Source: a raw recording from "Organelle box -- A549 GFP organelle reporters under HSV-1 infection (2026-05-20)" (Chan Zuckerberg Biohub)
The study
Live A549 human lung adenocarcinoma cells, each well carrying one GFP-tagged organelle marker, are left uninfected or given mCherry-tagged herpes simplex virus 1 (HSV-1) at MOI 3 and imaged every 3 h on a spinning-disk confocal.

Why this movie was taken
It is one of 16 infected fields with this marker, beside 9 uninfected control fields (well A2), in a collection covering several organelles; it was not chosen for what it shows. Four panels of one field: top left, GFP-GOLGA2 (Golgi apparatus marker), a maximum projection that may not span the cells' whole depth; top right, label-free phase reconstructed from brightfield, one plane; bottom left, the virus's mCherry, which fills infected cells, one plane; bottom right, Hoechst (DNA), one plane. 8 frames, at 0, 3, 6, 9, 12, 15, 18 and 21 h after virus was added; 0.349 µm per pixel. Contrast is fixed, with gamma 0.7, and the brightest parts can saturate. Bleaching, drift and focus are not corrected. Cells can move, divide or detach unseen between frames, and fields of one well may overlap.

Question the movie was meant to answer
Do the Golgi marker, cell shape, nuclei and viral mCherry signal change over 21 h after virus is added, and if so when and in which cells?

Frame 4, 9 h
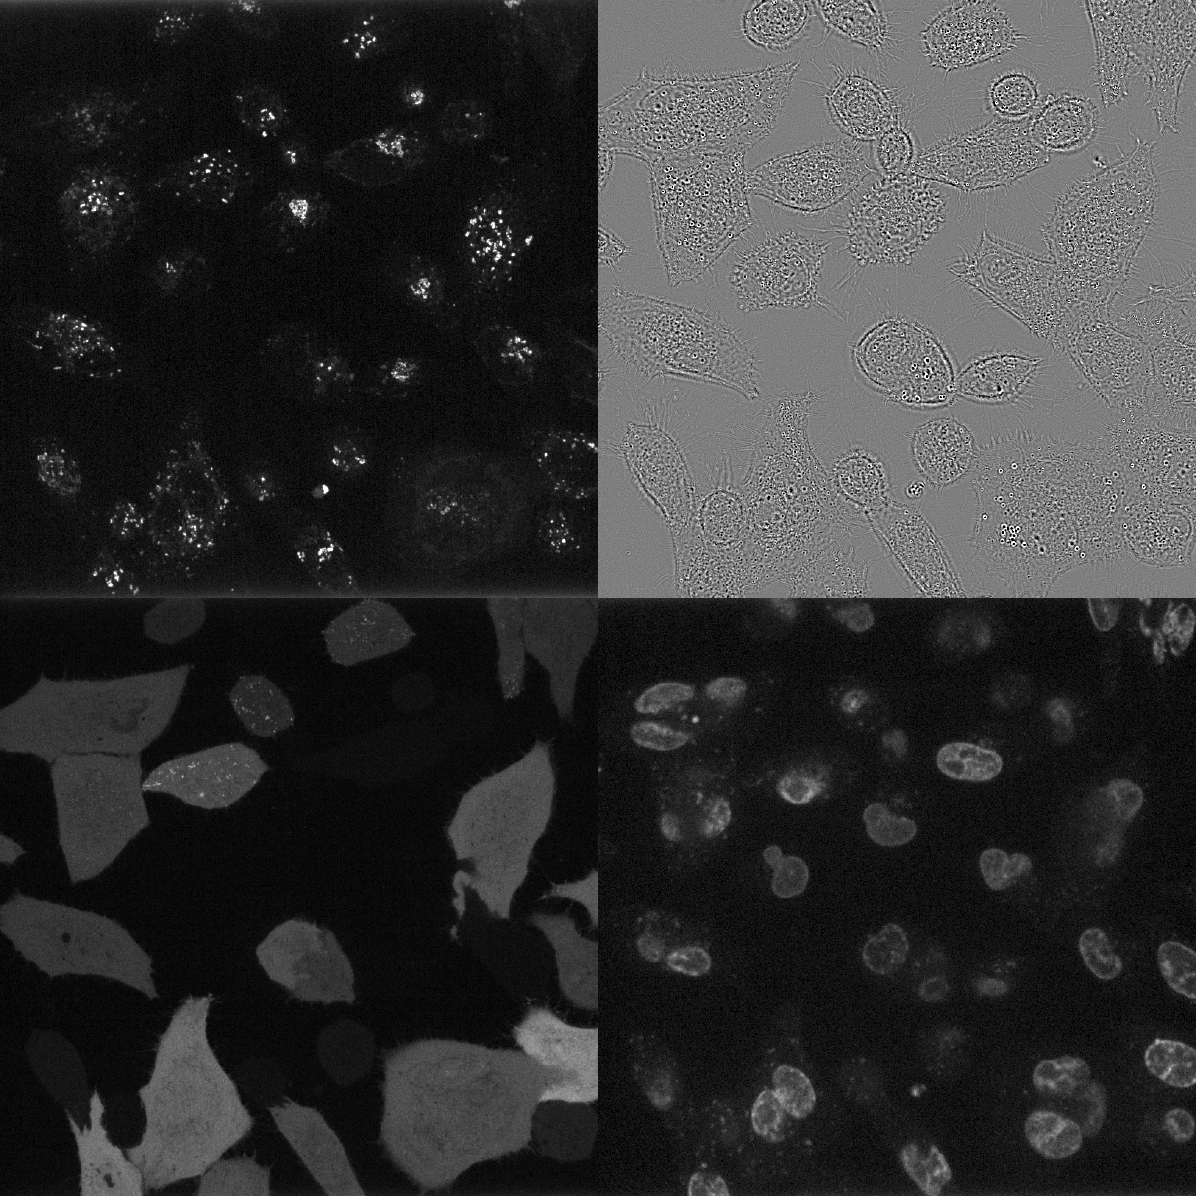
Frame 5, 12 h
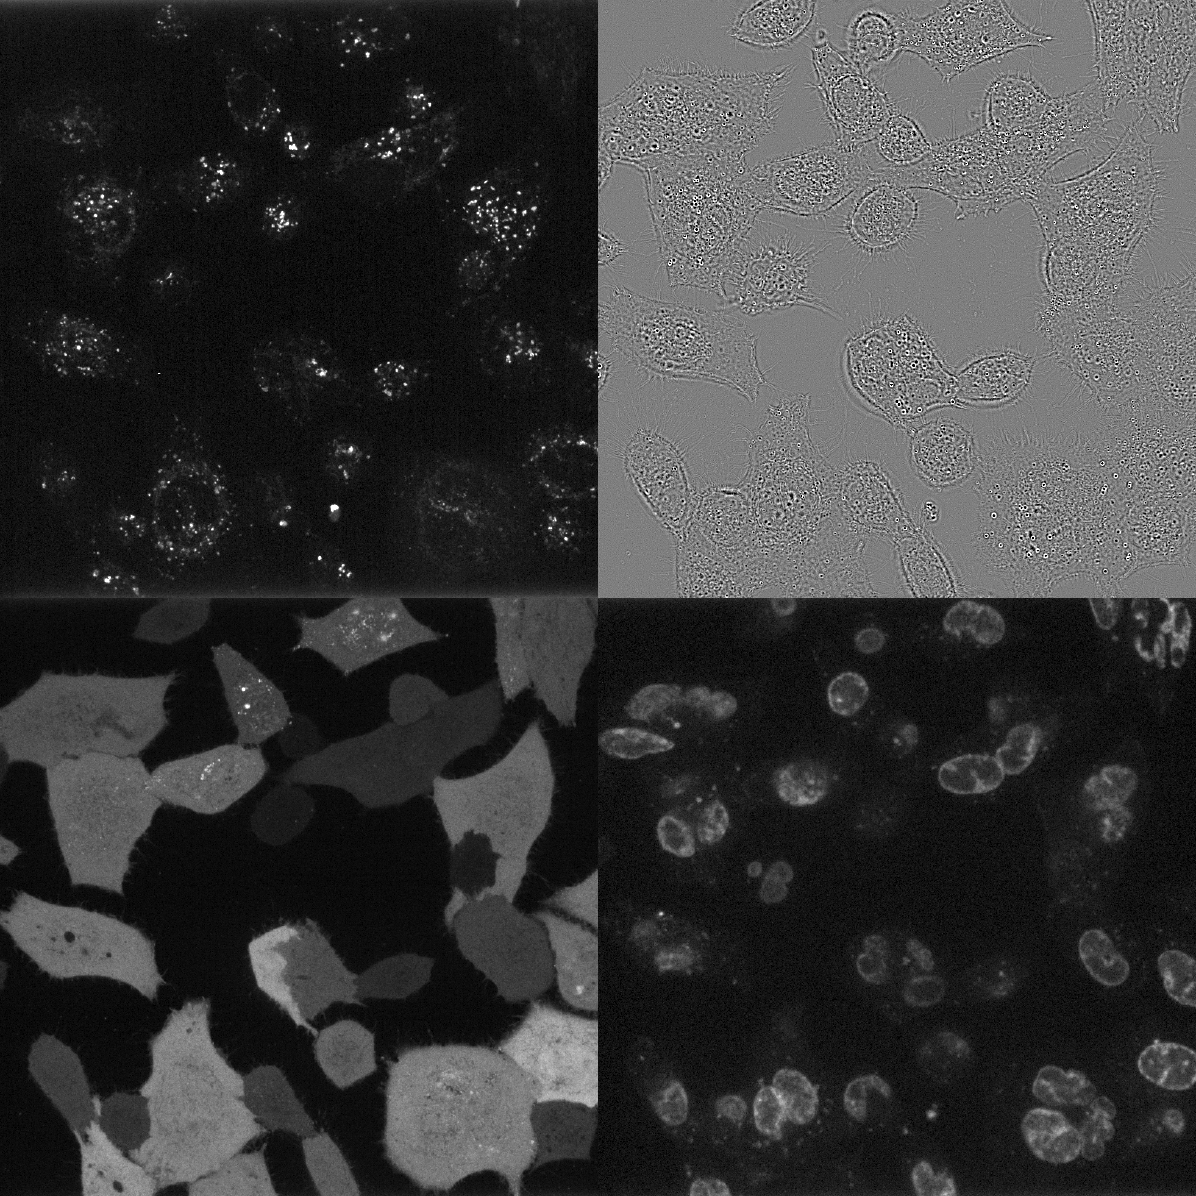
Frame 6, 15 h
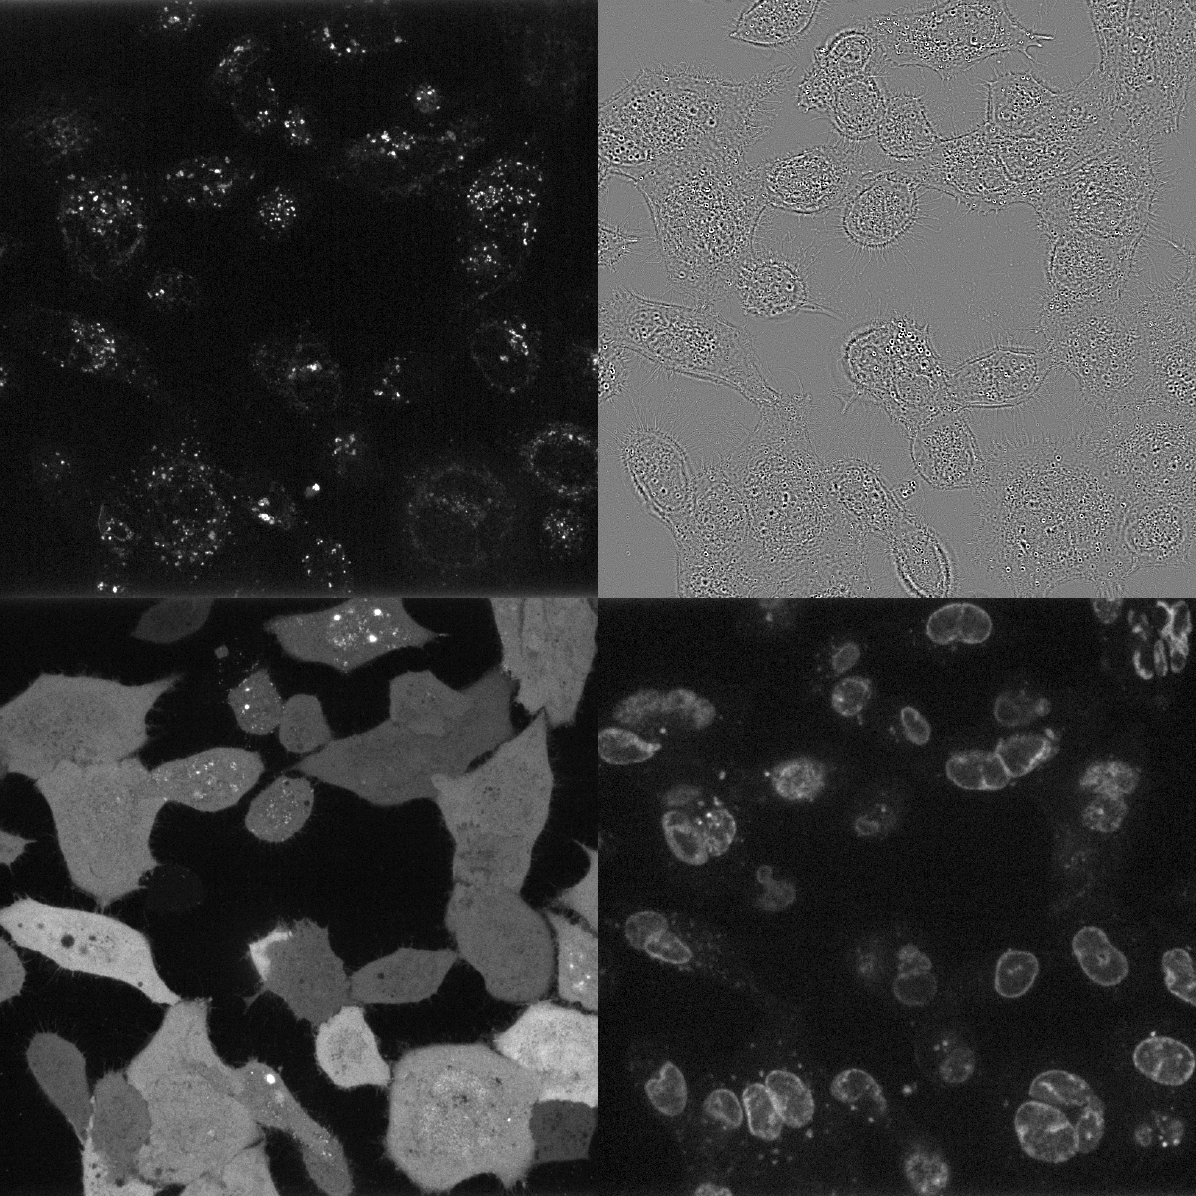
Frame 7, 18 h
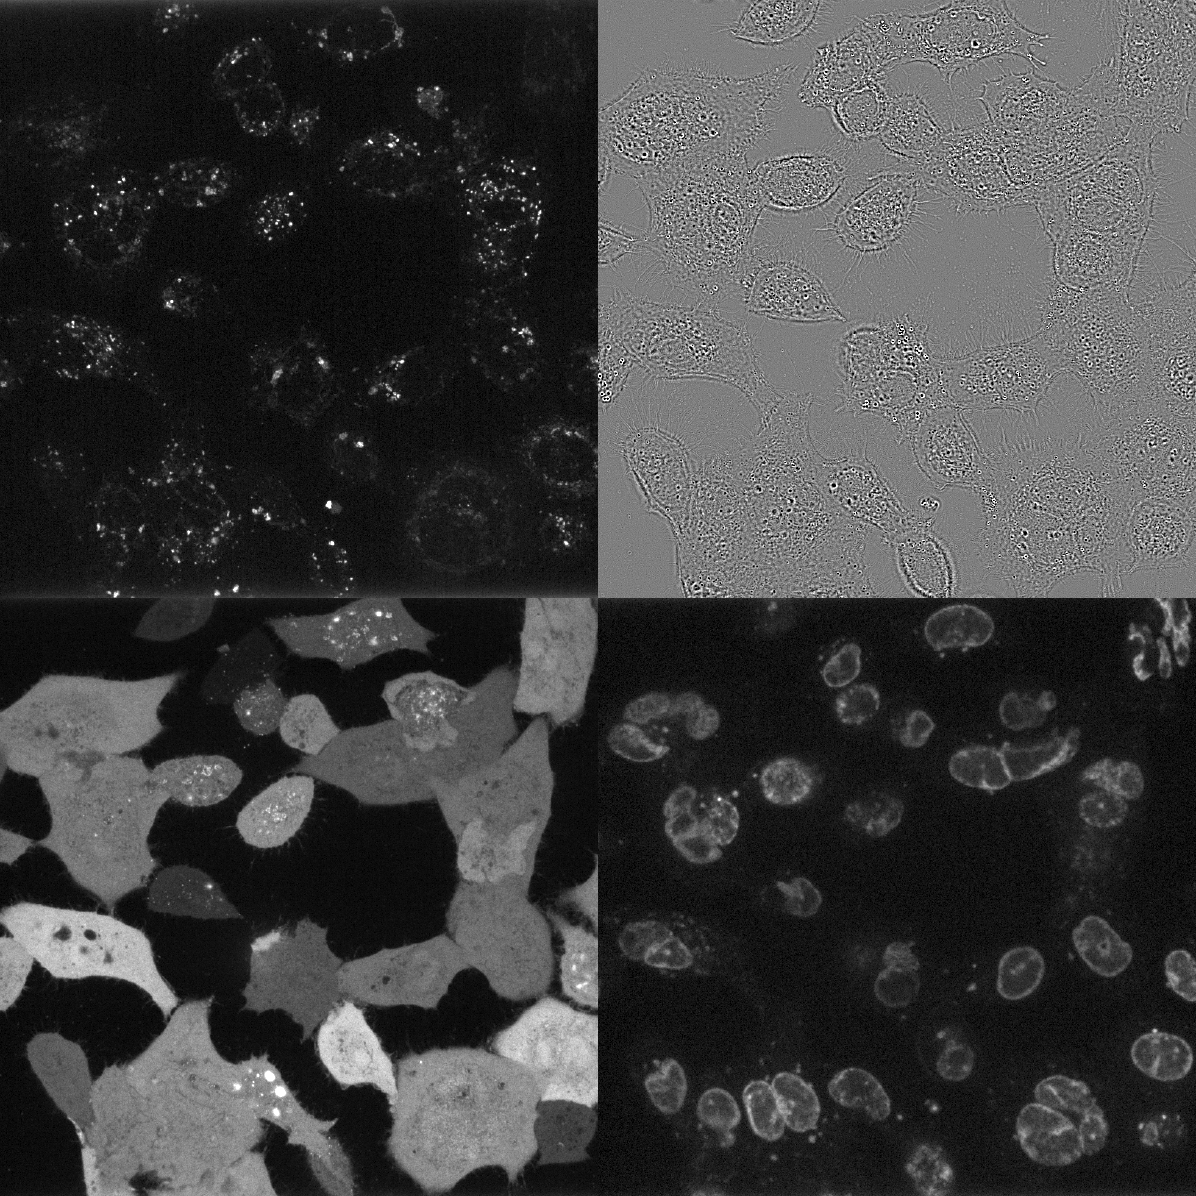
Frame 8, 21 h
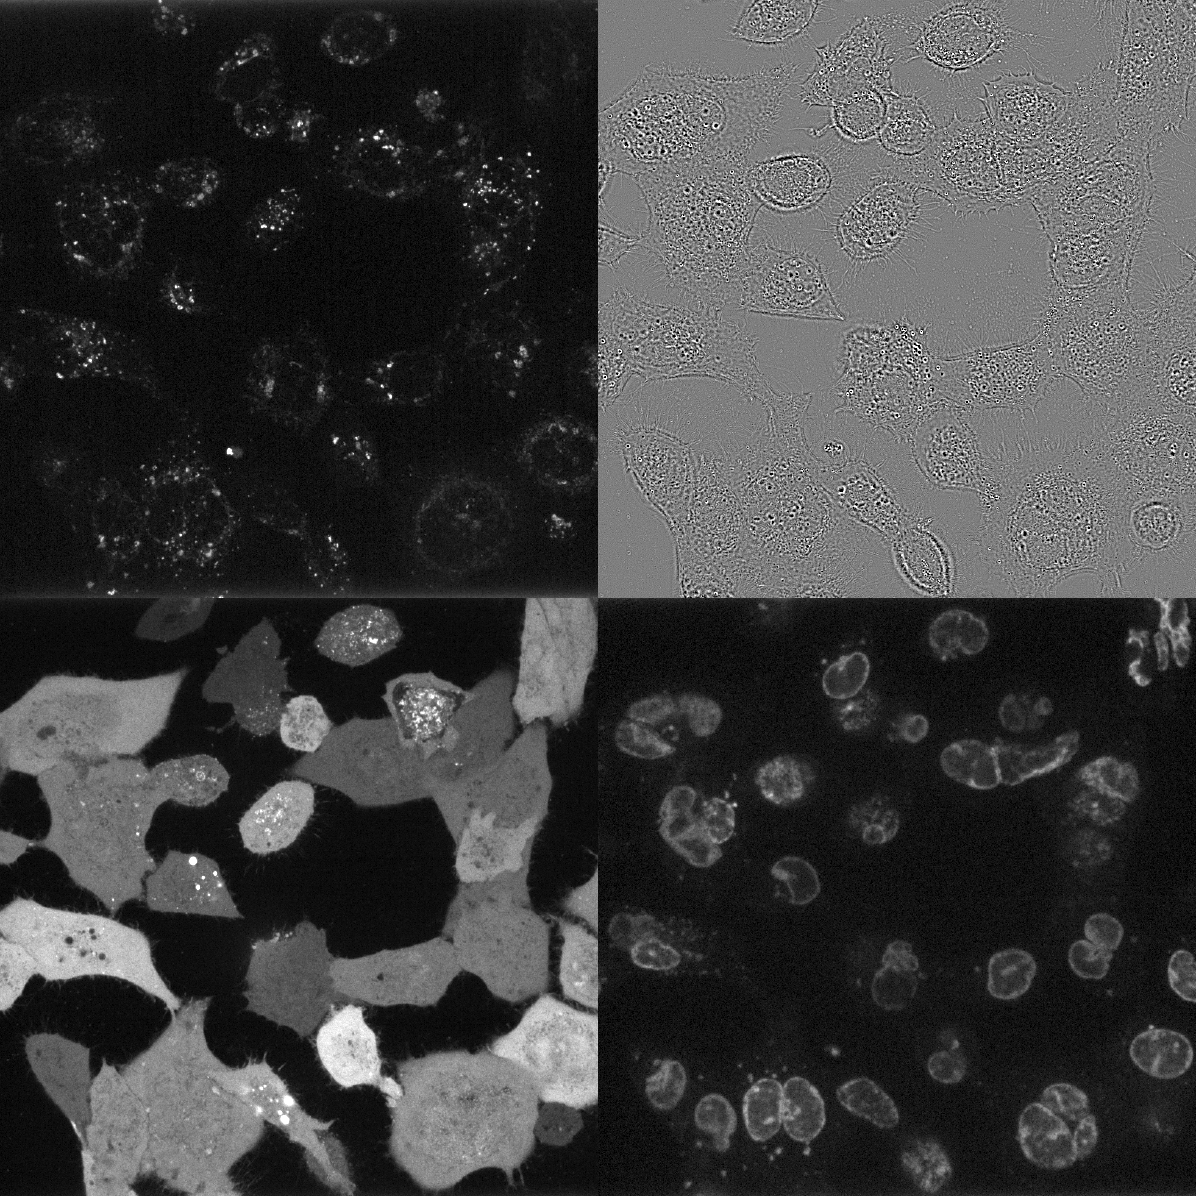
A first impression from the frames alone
A punctate infected body becomes enclosed by a dark moat and an outer mCherry rim, resembling a cell inside a cell. Seen: at 15 h this cell is smooth and evenly filled. At 18 h it has a granular core inside a brighter rim. At 21 h an angular core packed with bright puncta is separated by a complete dark cleft from a surrounding mCherry-positive margin. Notes 6 and 7 read this as shrinkage, but simple retraction should leave empty substrate outside the core, not a positive rim around it. Inference: it could be entosis or efferocytosis of one infected cell by another, which might pass virus on behind a membrane. Other options are a collapsing cytoplasm inside its own peripheral lamella, or a ring-shaped vacuole.

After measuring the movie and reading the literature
One infected cell's core separates from its rim
In one herpes-infected cell, the crowded centre became set off from the cell's flat outer edge by a dark, gappy ring; it resembles a cell inside a cell, but the images fit a single cell better and cannot settle it.

What cannot be tested comes first. mCherry and Hoechst are single planes every 3 h, with no membrane dye, so neither an inner membrane-bound cell nor one continuous membrane can be shown. Everything below concerns one cell.

The structure is real. The cell is evenly filled with viral mCherry at 15 h, has a speckled centre at 18 h, and at 21 h shows a punctate core, dark zone and positive rim. In linearised units the rim goes 195, 314, 314 while a moat patch goes 197, 237, 98, against background of 14-17. The moat is neither empty nor complete: it forms five pieces and nearly vanishes in some lower-right directions.

The cell-in-cell reading is not supported, though it is not excluded. No inner cell is visible in mCherry at 15 h. The visible nucleus lies in the core, with no distinct second nucleus in the rim, whereas entotic hosts show a crescent nucleus at the edge (PMC5624876). At 15 h the cell already has a smooth phase margin about 4 µm wide, as a flat lamella would.

Several measurements weaken my own reading. Smooth margins are ordinary (21 of 184 edge windows at 15 h), so this one does not identify the rim's owner. The left edge advanced by up to 3 µm between 15 and 18 h, so the outline was not static. A small Hoechst body, undetected above threshold at 12 h, is present by 15 h and could be a nuclear lobe coming into focus or taken-up material. Golgi signal within the core mask is 70 of 124 px at 15 h and 68 of 97 at 18 h, rising to 52 of 57; most outside pixels lie where the neighbour overlaps. And soluble mCherry should not differ threefold between rim and moat in open, continuous cytoplasm.

On balance I favour segregation within a single cell at about 65%: an organelle-rich centre set apart from its attached lamella. The cause is untested. The nearest paper opened, PMC7948757, reports Golgi fragmentation and microtubules bundled around the juxtanuclear region late in HSV-1 infection, which could favour this; the core-moat-rim form was not in the passages read. Overall mCherry does not fall from 18 to 21 h, so wholesale leakage is unlikely.

Projection did not make the moat, because mCherry is one plane; a step in height through that plane could. The form was seen in 1 of 4 infected fields opened and 0 of the 3 others; 12 infected fields were not opened, and controls lack mCherry. It is an odd single example of late cytopathic change.

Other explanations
1. Entosis or efferocytosis (about 12%). For: cleft plus positive rim; the small Hoechst body appearing by 15 h; a margin that advances 3 µm at 15-18 h could be a host protrusion. Against: entotic hosts show a crescent nucleus at the periphery (PMC5624876), none distinct here; no inner cell visible in mCherry at 15 h; the broad neighbour is dimmer than the rim (222 against 314) with a sharp border.
2. Rim belongs to another cell at another height (about 12%). For: overlapping cells, single planes, moving left edge. Against: rim and cell matched in mCherry at 15 h (195 and 187); no distinct rim nucleus.
3. Dying cell whose centre collapses or leaks (about 11% as a separate account). For: other infected cells show puncta with little diffuse mCherry. Against: summed mCherry over the outline rises from 1177 to 1361 at 18-21 h (a lower bound because of clipping), the area outside the core falls only 567 to 547, and the nucleus remains visible.
4. Within the single-cell account, a ring of vacuoles or packed membranes against true retraction: undecided; no bounding membrane is resolved.
5. Imaging: mCherry is a single unaveraged plane, so projection did not make the moat, but a dome or step in height crossing that plane could. Comparing it with GFP mixes one plane with a maximum projection. Gamma and clipping exaggerate puncta, not the moat.

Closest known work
Nearest opened: PMC7948757 (passages), HSV-1 dual reporter in HFF cells. Same: late rounding, Golgi fragmentation, microtubules bundled around and cleared from the juxtanuclear region. Differs: no dark moat or mCherry rim in the passages read; different cells and reporter. Left as new: only the visible core-moat-rim form, in one cell.
PMC5624876 (opened, passages): entosis in adherent A431 and MCF7. Same: inner body in a vacuole enclosed by a flattened host protrusion. Differs: two cells, crescent host nucleus, no virus.
PMC6249643 (opened, passages): HSV-1-GFP in HeLa by holo-tomography; cytopathic effect from 8-10 h, surface roughening at 16 h; no such structure in the passages.
PMC8310316 (opened, passages): HSV plaques show chromatin condensation then permeabilisation.
PMC11496782 (opened, passages): label-free phase after virus infection; passages do not describe this.
PMC5505699 (not opened; abstract): mitotic entosis with adherent hosts; no HSV.

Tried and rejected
A first ring detector missed the known target at 21 h and was discarded; the polar score found it but also scores inter-cell gaps and misses the 18 h stage. Outline overlap was demoted as evidence because edge tracing shows the left margin moved up to 9 px. The smooth phase margin was tested against other cell edges and proved common. Phase SD in hand-drawn patches was inconsistent. Rays toward the free upper edge partly ran off the cell and were not used for depth. Hoechst thresholds merge or split the nucleus, so areas are not interpreted. The two cells round near this site at 9 h were followed by eye only.

